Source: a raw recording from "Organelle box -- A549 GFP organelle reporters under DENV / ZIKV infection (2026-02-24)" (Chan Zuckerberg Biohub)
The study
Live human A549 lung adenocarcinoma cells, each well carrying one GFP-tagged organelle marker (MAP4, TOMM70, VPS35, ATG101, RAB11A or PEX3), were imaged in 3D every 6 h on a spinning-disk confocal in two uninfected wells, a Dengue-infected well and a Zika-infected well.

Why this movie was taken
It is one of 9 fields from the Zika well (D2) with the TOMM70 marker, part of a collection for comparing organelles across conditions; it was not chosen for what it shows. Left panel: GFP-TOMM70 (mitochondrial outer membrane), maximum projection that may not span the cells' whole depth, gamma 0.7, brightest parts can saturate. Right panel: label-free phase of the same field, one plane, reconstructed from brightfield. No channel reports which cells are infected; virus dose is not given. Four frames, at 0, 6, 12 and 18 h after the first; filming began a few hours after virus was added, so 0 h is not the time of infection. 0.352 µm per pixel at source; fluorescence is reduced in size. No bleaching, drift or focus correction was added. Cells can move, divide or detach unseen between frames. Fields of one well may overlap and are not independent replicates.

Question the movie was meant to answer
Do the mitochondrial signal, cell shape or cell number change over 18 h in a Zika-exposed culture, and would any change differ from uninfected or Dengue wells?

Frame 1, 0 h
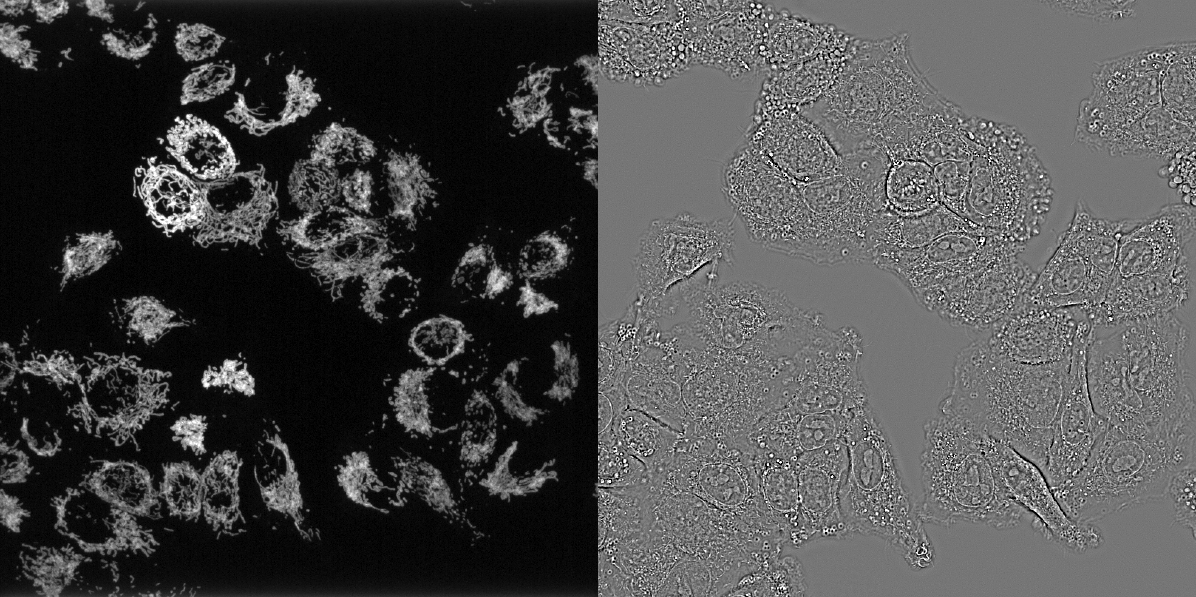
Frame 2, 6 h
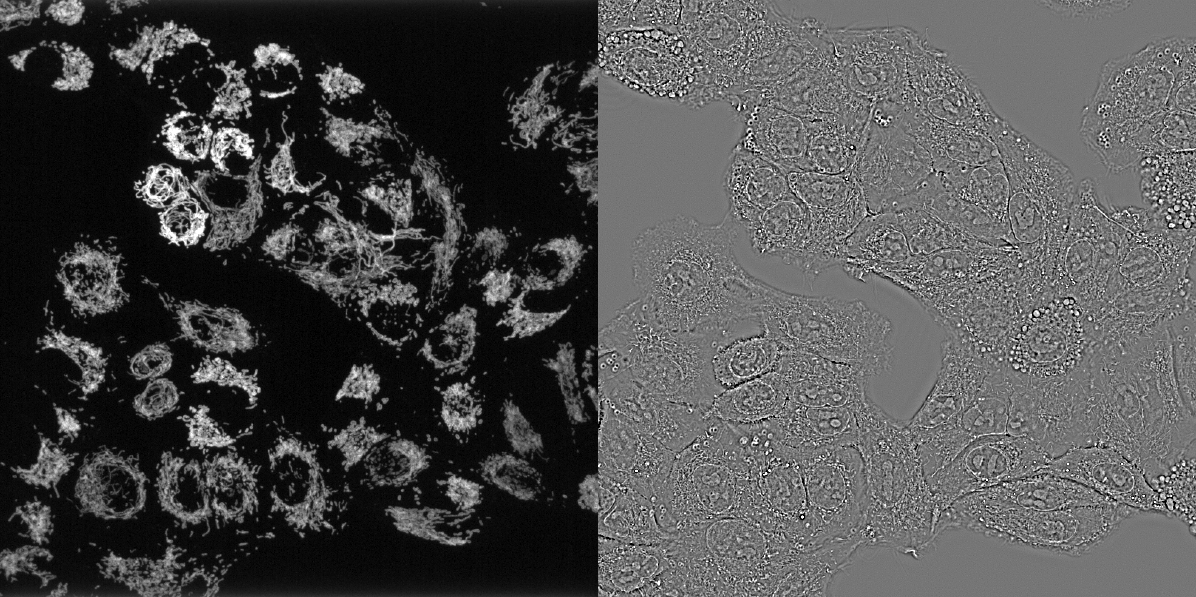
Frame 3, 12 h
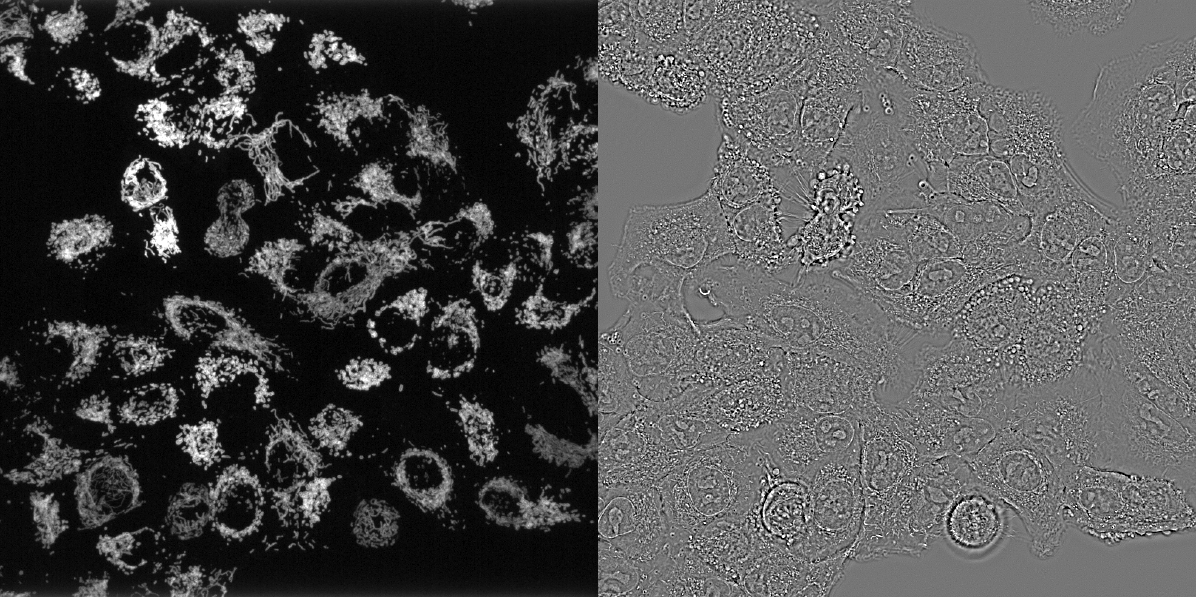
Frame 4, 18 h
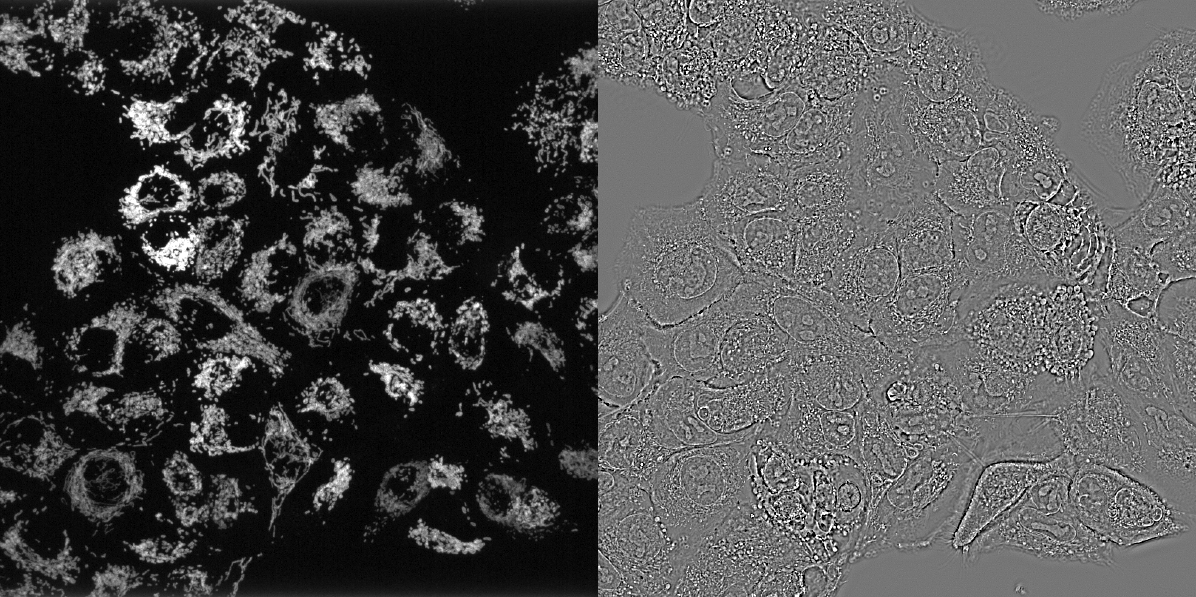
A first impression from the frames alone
Patchy, progressive shortening of mitochondria without loss of TOMM70 signal or cell number. Seen: tubular networks are common at 0 h and short, separate pieces are common by 18 h, while mitochondria keep their TOMM70 signal and the culture keeps dividing. The earlier measurement found about a fifth more free ends per network length here. It found a similar gain in one other Zika field and one Dengue field, and a tenth or less in three uninfected fields, one of them as crowded. Known: network shape balances fission against fusion, and flaviviruses can shift it either way depending on cell type. Inference: cells exposed to either virus may move toward fission, or lose fusion, before cell loss begins. One well per virus cannot separate this from well effects, medium depletion or focus.

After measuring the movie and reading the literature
Mitochondria shorten in one Zika-exposed well
In two fields of one Zika-exposed well, mitochondria in many lung cancer cells went from thread-like to short and bead-like over 18 hours while the label was kept and some cells still divided; four uninfected fields changed less on most measures but not all, and infection as the cause is untested.

First, what could not be tested: no channel marks infected cells, there is one Zika well, and nothing reports fission or fusion. Cause and mechanism are therefore inference.

Mitochondria form networks whose shape reflects the balance of fusion and fission. In this field, long threads are common at the first frame and short rods or beads at 12-18 h. Cells differ: some keep fine tubules beside granular ones. One bright lineage followed by eye changes the same way. In shuffled crops scored by eye, 9 of 12 Zika crops at 18 h got the top fragmentation score, against 1 of 12 at 0 h and 1 of 24 uninfected crops at 18 h. I had already seen the fields, so this is supporting evidence only.

How bead-like each stretch is rises x1.41 (95% interval 1.18-1.68) here and x1.39 (1.21-1.60) in a second field of the same well, against x1.05-1.23 in four uninfected fields. The excess survives adjustment for brightness and local signal. The intervals overlap, however. Free ends rise 18% and 22% in Zika, as the first reader said, but 16% in one uninfected field, and a stricter threshold nearly removes the difference. In sparse regions, that uninfected field changes more than the main field in both free ends and piece length. The change over time is real; its specificity to the Zika well is moderate.

Artefacts: blur large enough to copy the effect would widen tubules by 20% or more, but they widened 2-3%; noise and brightness do nothing, and artificial cuts raise the measure modestly. Maximum projection can make overlapping tubules look bead-like, and a change in cell height could add to the result; only the 3D stack would settle this.

Total signal rises 24%, so TOMM70 is not lost, but it rises less than in uninfected fields (31-58%); cells were not counted.

I put infection as cause at 55-60% and a well effect at about 28%. Shared drift from crowding or medium ageing probably contributes. Dengue is not supported: x1.19 (0.98-1.42) lies within uninfected scatter.

The record reports no result and I found no paper for it. The nearest known result is Dengue in A549, where the viral protease cleaves mitofusins and fusion is impaired (PMC4696832). Zika fragments mitochondria in neural, retinal and trophoblast cells; elongation is reported in Huh-7. What remains new is only Zika in living A549 over time, which I did not find in print. Antigen staining at the end, comparing positive and negative cells within replicate wells, would decide.

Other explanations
1. Well effect (position, temperature, medium, cell line handling). FOR: one Zika well only; its total signal grows less than in uninfected wells. AGAINST: field-mean blobness starts alike (0.066, 0.068 against 0.062-0.068). Not excluded; about 28%.
2. Crowding, medium ageing or light exposure common to all wells. FOR: every field rises (x1.05-1.23 uninfected), and un2_0 exceeds the main field on sparse-region measures. AGAINST: the Zika excess survives brightness and local-signal adjustment. A probable contributor; as sole cause about 10%.
3. Focus, projection or threshold. The maximum projection may miss part of a cell's depth, and overlapping tubules can look bead-like, so changes in cell height could contribute; this needs the 3D stack, which I do not have. AGAINST: widths hardly change, isolated pieces are visible at cell edges, sharp tubules sit beside granular cells. About 4%.
4. Mitosis or ordinary A549 heterogeneity (mito-bulbs, PMC7993880). AGAINST: most granular cells look spread and interphase; the same line in other wells changes less. Under 3% alone.
5. Early death. AGAINST: label kept, divisions seen. Death was not measured.

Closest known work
Nearest: PMC4696832 (passages opened), Dengue type 2 in A549. Same cell line, a flavivirus: less mitochondrial intermixing at 24 h, mitofusins cleaved by the viral protease, short mitochondria with active protease. Differs: Dengue, not Zika.
PMC7785723 (passages opened): Zika in neural stem cells and SNB-19 at 24 h; short rods and swollen puncta, correlated with viral protein, MFN2 lowered. Differs: cell type, stained endpoint.
PMC7381349 (passages opened): Zika in retinal pigment epithelial cells, 48 h; fragmentation. It cites elongation in Huh-7. Differs: cell type, fixed cells.
PMC10539660 (passages opened): Zika in JEG-3; round, shortened mitochondria from 4 h, NS4A and DRP1 involved. Differs: cell type.
PMC7993880 (passages opened): swollen mitochondria in uninfected A549, a confounder.
PMC12713146 (opened): no match for A549 or mitochondria.
Left as new: only the virus-cell pairing and the 18 h time course in living A549. Not found in checks, which search titles and abstracts of open papers only.

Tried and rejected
Field-wide defocus: matching blur would widen tubules by 20% or more, not 2-3%. Noise and brightness scaling: no effect. Skeleton ends as sole evidence: threshold-dependent, and largest in an uninfected field in sparse regions. Swelling: pieces look thicker, but width rose only 2-3%. 'Either virus': Dengue lies within uninfected scatter. First blobness script failed and was rerun. A further movie was refused, so other10 = uninfected2_0 is inferred. Not run: cell-by-cell tracking, cell counts, 3D shape.

